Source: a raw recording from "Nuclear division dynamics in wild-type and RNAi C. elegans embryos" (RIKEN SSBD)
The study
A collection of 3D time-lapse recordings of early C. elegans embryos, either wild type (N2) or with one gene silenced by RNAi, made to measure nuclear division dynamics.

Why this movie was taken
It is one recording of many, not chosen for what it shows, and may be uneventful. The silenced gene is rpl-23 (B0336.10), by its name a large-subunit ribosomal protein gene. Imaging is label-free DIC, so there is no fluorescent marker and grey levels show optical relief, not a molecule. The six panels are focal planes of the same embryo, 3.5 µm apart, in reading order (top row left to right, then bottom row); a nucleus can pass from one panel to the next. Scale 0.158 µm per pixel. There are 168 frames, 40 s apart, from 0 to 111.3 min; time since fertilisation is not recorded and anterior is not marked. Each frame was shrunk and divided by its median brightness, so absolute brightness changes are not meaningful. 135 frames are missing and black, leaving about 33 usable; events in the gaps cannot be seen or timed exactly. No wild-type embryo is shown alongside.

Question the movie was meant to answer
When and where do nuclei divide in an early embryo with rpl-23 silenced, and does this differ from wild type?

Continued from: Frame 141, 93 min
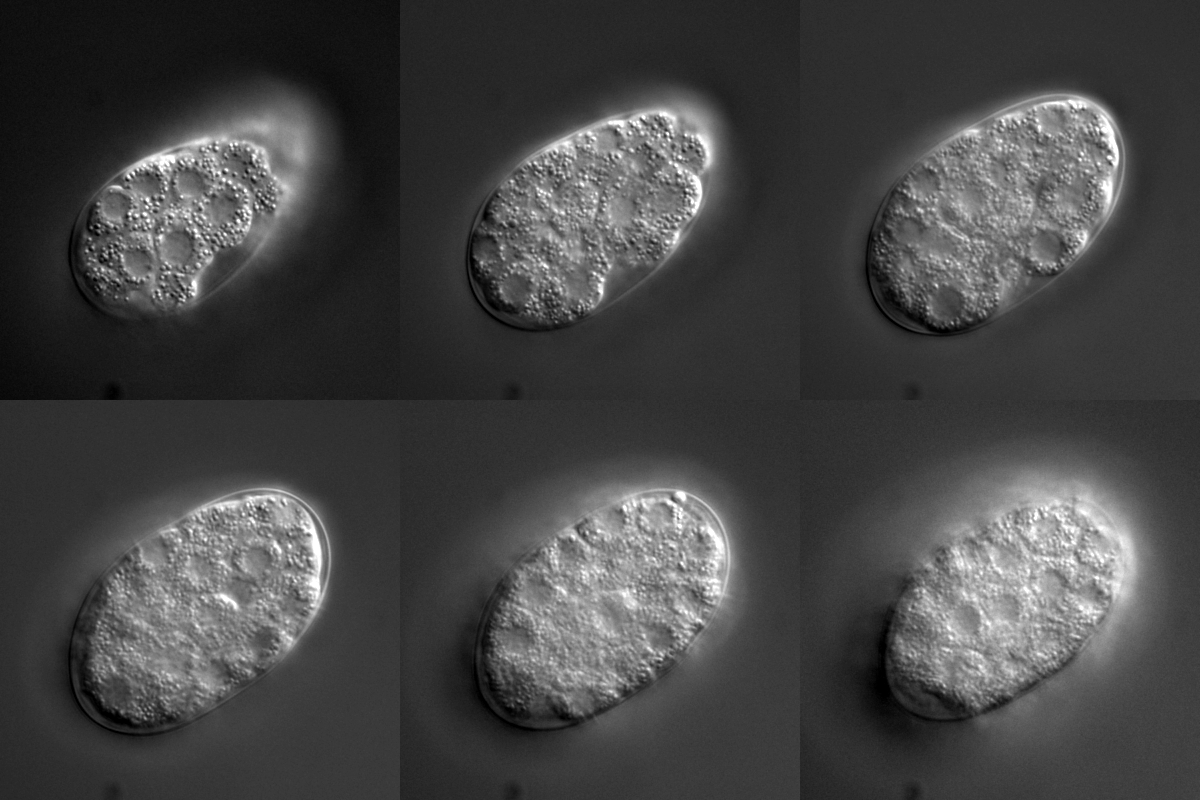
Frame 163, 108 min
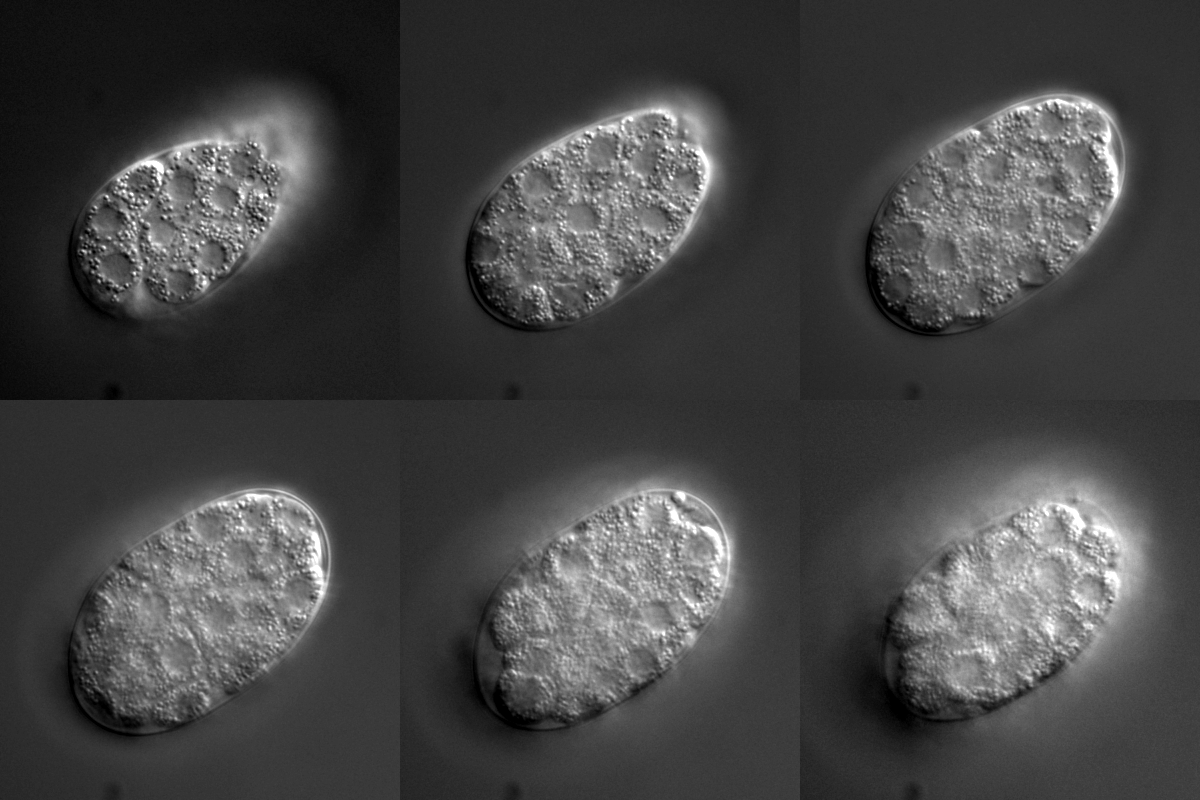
Most visible cells are in interphase while surface cells have probably closed over the gastrulation-like depression. The hollow was still open at 97, 99 and 103 min, and closed only between 103 and 108 min, leaving a shallow notch with nucleated cells lining that surface. In wild type, neighbours seal over the internalised E cells, and mesoderm and other cells follow them in from the ventral side (PMC3583717), so a hollow that outlasts E entry could reflect later ingressions. Division and rolling remain possible contributors to the final closure.

The large rounded cell beside the hollow has divided: it swells and loses its crisp nucleus by 97 min, and by 99 min a smaller cell behind a new cleft stands in its place. Such mitotic rounding also deepens the hollow's edges, so its shape is not a pure readout of ingression.

About seven nuclei are outlined in the top plane, with more in the second. Top-plane nuclei keep their outlines and places at 97, 99 and 103 min, so most AB-derived cells are probably still in the interphase seen at 93 min.

The probable E daughters' large nuclei have not reappeared, and smaller nuclei lie near their former place from 97 min, which supports their division. New clefts have opened under the shell at both ends, including around a rounded cell near the polar body, probably from local rounding or repacking. rpl-23 RNAi still causes no obvious arrest.

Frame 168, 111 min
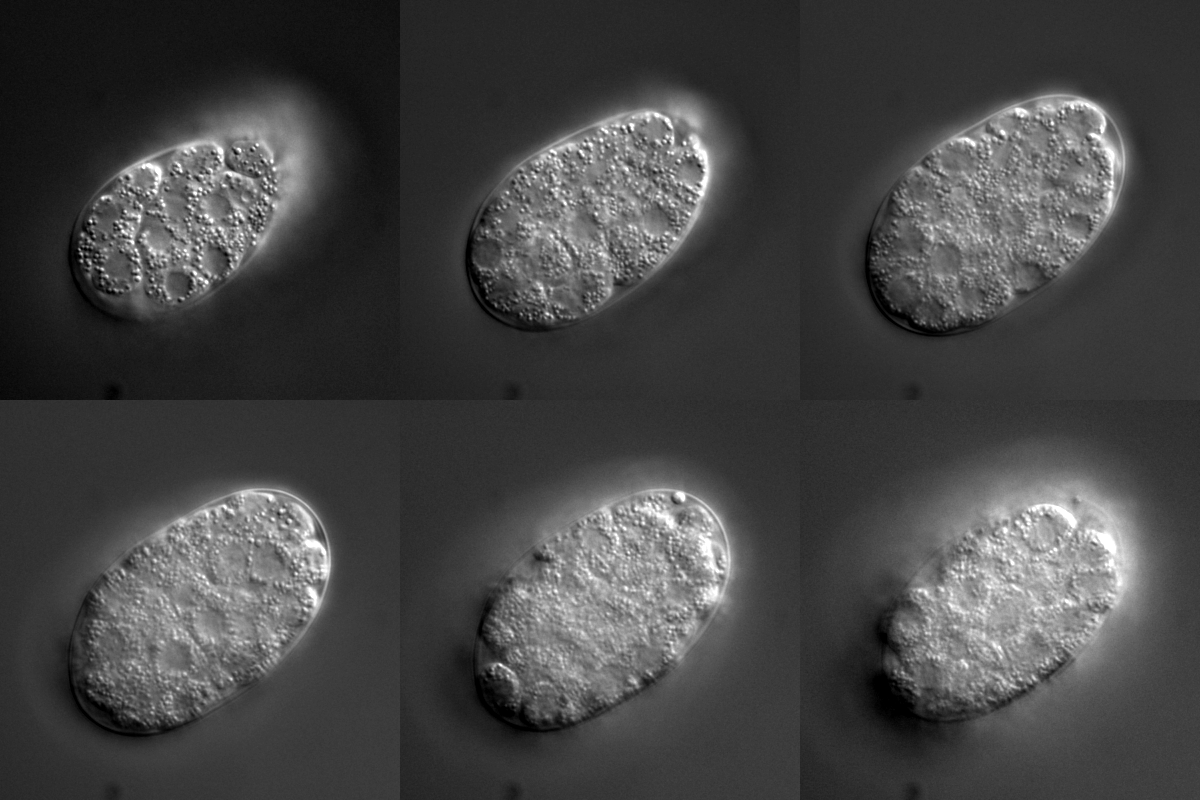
The embryo appears to be starting another division round, led by cells in the anterior half, probably AB-derived. Several round nuclei outlined there in the second plane at 108 min have vanished or softened, as envelope breakdown would produce, while about six top-plane nuclei, mostly posterior, and one large posterior nucleus in the third plane stay outlined. Entry is therefore staggered, though some nuclei may have shifted in depth.

The cell near the polar body rounds up by 109 min, then its outline breaks into smaller lobes in the fourth and fifth planes, probably cytokinesis. A neighbour in the sixth plane bulges outward but keeps a crisp nucleus, so repacking also contributes.

If these are AB cells, 93 and 108 min probably belonged to one long interphase. Successive AB rounds would then be spaced progressively further apart, as in wild type. The flank depression has not reopened, supporting closure, but ingression stays unproven. The recording ends with no obvious rpl-23 RNAi arrest; subtle slowing needs matched controls.

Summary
Early *C. elegans* cleavage divides a fixed volume of maternal cytoplasm. Cortical polarity biases spindle pulling, and each lineage keeps its own cell-cycle clock. The zygote, in mitosis at 0 min, had split unequally by 4 min. AB and P1 had divided by 21 min, and P1's division was also unequal. The four-cell group rolled within the shell by 25 min. ABa and ABp divided together by 29 min, EMS and P2 by 37 min, and P2 left a small probable P3. AB-derived cells then divided in roughly synchronous rounds seen near 44, 63 and 85 min, with another probably starting at 111 min. Other lineages lagged: probable MS and E kept interphase nuclei through the 44-min round and divided by 54 min, and probable MS daughters divided between 69 and 73 min. Nuclei re-formed and enlarged after each round. A flank hollow appeared by 80 min beside probable E daughters, narrowed by 85, was open again from 93 to 103 and had largely closed by 108 min, consistent with gastrulation. Late cell identities rest on position and timing.

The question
Largely answered for gross timing and order. The movie brackets the early divisions: zygote 0–4 min, AB and P1 15–21, ABa and ABp 25–29, EMS and P2 32–37 (EMS entered mitosis first, by 32 min). Later AB rounds fall at about 37–45, 57–63 and 83–93 min, with incomplete counts. Unequal divisions (4, 21, 37 min) and AB-first timing (15, 29 min) match the wild-type pattern, and no cleavage arrest appears. From first cytokinesis to telophase of ABa and ABp took about 25 min here and about 26–28 in three wild-type recordings matched by eye; to the next AB telophase, about 40 against 41–42. A fourth wild type ran slower, and a second rpl-23 embryo took about 27–28 min for the first interval, so no slowing is evident. Differences of a minute or two cannot be judged: gaps hide most divisions, temperature is not stated, and silencing was not verified. Maternal ribosomes could also mask an effect.

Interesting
1. The egg is small: its shell measures about 49 by 28 µm, against 50–56 by 31–35 µm in four wild-type embryos and about 56 by 31 µm in the other rpl-23 embryo. Reduced translation during oogenesis could limit egg size, or this may be normal variation. The wide anterior gap under the shell is less telling: wild types have similar ones, and here it filled by 15 min, reopened at 29–37 min and largely filled again. The size is measured, its link to rpl-23 weak. Test: measure many eggs from silenced and control mothers.

2. AB rounds grew further apart, from roughly 10–15 min early to over 20 min late. Falling cell size could cause this: in wild-type embryos AB cycle length follows a power law with cell volume (PMC4309120). Changing nuclear-to-cytoplasmic ratio or checkpoint activity could also contribute. Lengthening is fairly sure, exact values are not. Test: track histone-labelled nuclei in matched control and RNAi embryos, altering embryo size or checkpoint genes.

3. The flank hollow narrowed, reopened and closed (80–108 min). It could be E ingression followed by later ingressions and neighbour spreading, or repeated mitotic rounding at the surface; a cell at its edge did divide at 97–99 min. I am moderately confident of gastrulation, less so of its mechanism. Test: image an endoderm reporter, membranes and NMY-2 without gaps.

